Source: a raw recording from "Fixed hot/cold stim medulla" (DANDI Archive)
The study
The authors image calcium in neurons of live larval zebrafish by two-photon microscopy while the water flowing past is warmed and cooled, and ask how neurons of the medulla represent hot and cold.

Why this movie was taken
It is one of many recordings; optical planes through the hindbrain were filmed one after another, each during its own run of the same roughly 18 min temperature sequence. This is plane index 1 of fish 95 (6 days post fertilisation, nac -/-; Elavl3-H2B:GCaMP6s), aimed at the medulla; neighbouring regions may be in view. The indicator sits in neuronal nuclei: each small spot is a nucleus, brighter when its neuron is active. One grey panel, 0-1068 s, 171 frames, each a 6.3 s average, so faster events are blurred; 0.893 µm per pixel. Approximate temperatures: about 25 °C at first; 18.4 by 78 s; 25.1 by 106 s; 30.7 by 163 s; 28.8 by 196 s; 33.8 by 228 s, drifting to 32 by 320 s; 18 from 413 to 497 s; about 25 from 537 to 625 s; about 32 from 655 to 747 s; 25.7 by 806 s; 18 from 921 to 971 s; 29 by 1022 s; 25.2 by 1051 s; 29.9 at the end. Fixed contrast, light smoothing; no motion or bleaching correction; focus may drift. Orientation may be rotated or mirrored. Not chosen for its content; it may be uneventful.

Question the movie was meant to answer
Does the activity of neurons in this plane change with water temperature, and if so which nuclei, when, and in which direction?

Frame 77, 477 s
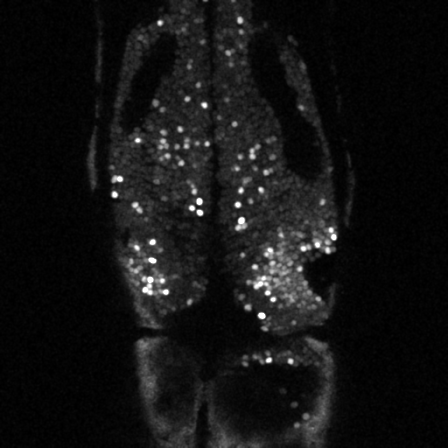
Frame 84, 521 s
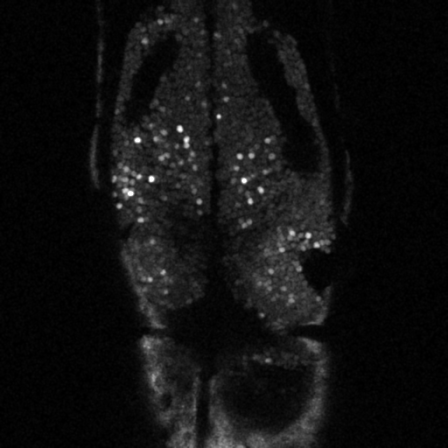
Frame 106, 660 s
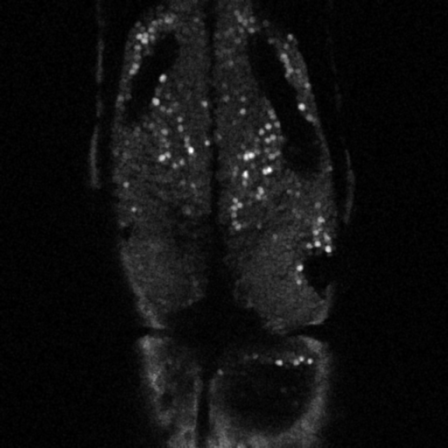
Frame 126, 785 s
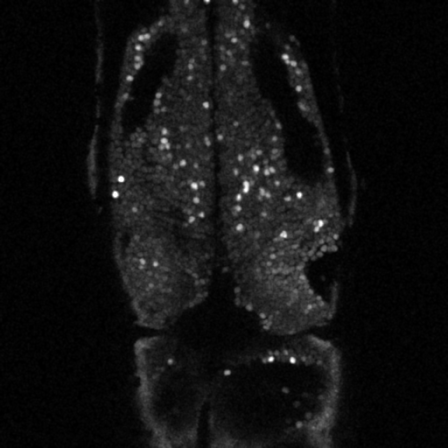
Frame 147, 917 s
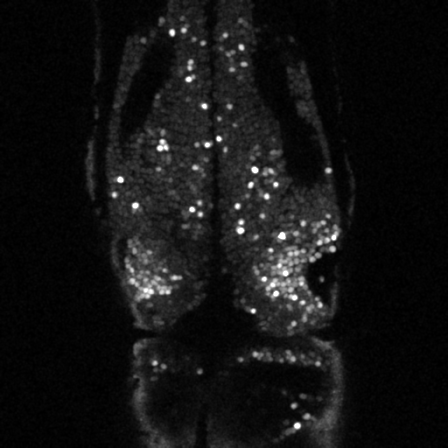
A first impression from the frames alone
Activity near 25 °C appears to depend on whether the fish came from cold or from heat. Seen: at 547-609 s, after the cold, the front hindbrain is sparse and dim. At 823-854 s, after heat and at a similar temperature, many more front nuclei are active, clearly on the slit-pocket side, and medial cells are busier. At 854 s the water had been near 25 °C for roughly 45 s, so slow indicator decay is unlikely to explain it. Inference: these circuits may report temperature relative to recent history (contrast coding, adaptation, or rebound after heat suppression). The imaging plane is not the same in the two periods, and the water may have been drifting slightly below 25 °C in the second.

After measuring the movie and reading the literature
Right front hindbrain quieter after cold, mostly focus
In one larval zebrafish most of the apparent difference in brain activity at 25 °C after cold and after heat comes from a shift of focus, but at matched depth about 63 of 76 nuclei in the right front hindbrain were brighter after heat, a comparison that had to be made between two separate recordings.

The test this claim needs, the same nuclei in one run and one focal plane held at 25 °C from both directions, does not exist in these files. What follows is the nearest substitute.

The reader saw sparse, dim front hindbrain nuclei near 25 °C after cold and many bright ones after heat. The pixels show that: 245 cold-preferring nuclei averaged 4.4-4.9 after cold and 8.6 after heat. But the focus moves with water temperature and overshoots, so the two periods show different slices (structural correlation 0.85 between, 0.98-0.99 within; visible in the tectum). Cold-preferring nuclei rise while hot-preferring nuclei fall by similar amounts, as expected when slices are exchanged. Sampling a single plane therefore produces most of the raw contrast.

A second run of the same fish drifted, after its cold step, into the slice this movie shows after heat (correlation 0.98; silent-nucleus texture 0.71). There, about 63 of 76 right-front nuclei were brighter after heat (ln ratio 0.38 [0.29, 0.47]). Left front rose less (about 41 of 60, 0.17), and the caudal region, which the claim does not include, rose as much as left front (about 49 of 68; ratios 1.23 and 1.22). Left front and medial changes are thus not separable from a general difference between runs; only the right front (ratio 1.59) stands out.

For a real effect there: within the second run, right-front nuclei after cold were as quiet as in hot water (-0.04), and this run's resting baseline was already higher than after cold (about 57 of 76). A within-run hint agrees on the right (2.13 at 23.8 °C warming against 2.78 at 24.7 °C after heat) but scarcely on the left (2.62 against 2.72), and it uses single frames during fast refocusing. Against it: cooling within the second run raised right-front nuclei by only 0.09, and right-front activity declined after heat while the water cooled further, though depth changed too.

If real, the biology is probably ordinary: cooling-sensitive cells quietened by warming. After heat they exceeded rest by only 0.14, so a heat rebound is weakly supported; the water was still falling slowly, so rate and history cannot be separated. Mechanism is untested.

Replication is thin. The raw contrast appears in five of five other movies, but with usable depth match only one of two fish-71 planes keeps it (+0.15 against +0.03, CI including 0), in different anatomy. The nearest paper opened, PMC12151342, shows that swimming in larval zebrafish depends on temperature and its change. What remains new is a one-fish, one-sided hint.

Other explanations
(a) Focal shift alone: explains most of the raw contrast; a residual mismatch remains possible in the matched pair (texture 0.71, against 0.83 to this run's own baseline). About 0.2 as the whole cause.
(b) Run difference: four other regions, including caudal, are also higher in this run (ratios 1.14-1.23), so a general offset is likely and accounts for the left front; it may contribute to the right. Silent-nucleus brightness also differs (0.32 against 0.25) and was divided out. About 0.2-0.25 as the whole cause.
(c) Still-falling or cooler water: the after-heat window falls about 0.02 °C/s. Rate and history cannot be separated. Absolute temperature alone fits less well: right front 2.78-3.28 at 26.6-25.3 °C cooling, against 1.80-1.97 at 25.1 °C after cold, though between runs.
(d) Slow indicator decay: wrong sign.
(e) Heat-specific rebound: weak; after heat exceeds rest by only +0.14 right and +0.07 left, and conditions before the recording are unknown.
(f) Bleaching: wrong direction within this run.
(g) Processing: single-plane sampling produces most of the raw contrast. The 6.3 s averaging cannot make a difference lasting tens of seconds but blends focus in transition frames 17-18. Display scaling differs between movies; it was inverted using the stated gamma and limits and then normalised, which assumes those values are right.

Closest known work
Nearest opened: PMC12151342 (passages), larval zebrafish: swim initiation depends on absolute temperature and its change, using 10 s of temperature history. Same animal and same principle; differs in being behaviour and modelled neurons, with no cold/heat comparison at 25 °C in the passages read. Left as new: only a right-front, one-fish, cross-run hint that cold-preferring nuclei show it.
PMC10624821 (passages): fly second-order thermosensory neurons follow temperature change independent of absolute temperature. Same principle, different animal and faster steps.
PMC13171105 (opened; search words gave no match): mouse cold-selective spinal neurons; history not examined by me.
PMC5985529 and PMC10909144: cited zebrafish heat-circuit and navigation papers, not in the open collection, unread.
Phasic cold receptors that fall silent on warming are established knowledge, not tested here.

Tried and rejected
Within-movie depth matching in fish 95: depth ranges do not overlap; best matches are transition frames. Cold-plateau-selected nuclei as readout: circular, since the cold plane resembles the after-heat plane; hot-preferring nuclei fell by a similar amount. Whole-region means and percentiles: same confound. Cold-tuned subset across runs: partly circular, not used for the main claim. Fish 71 as a replicate of the front: deeper anatomy. Plane 14 of fish 95: texture match too low (0.10-0.23). Withdrawn from my first draft: a two-sided front effect, a fixed temperature threshold being excluded, and cells being silent after cold (28 of 76 right-front nuclei still exceeded twice the silent level, against 23 of 76 in the hot plateau). Two searches were refused at the limit.

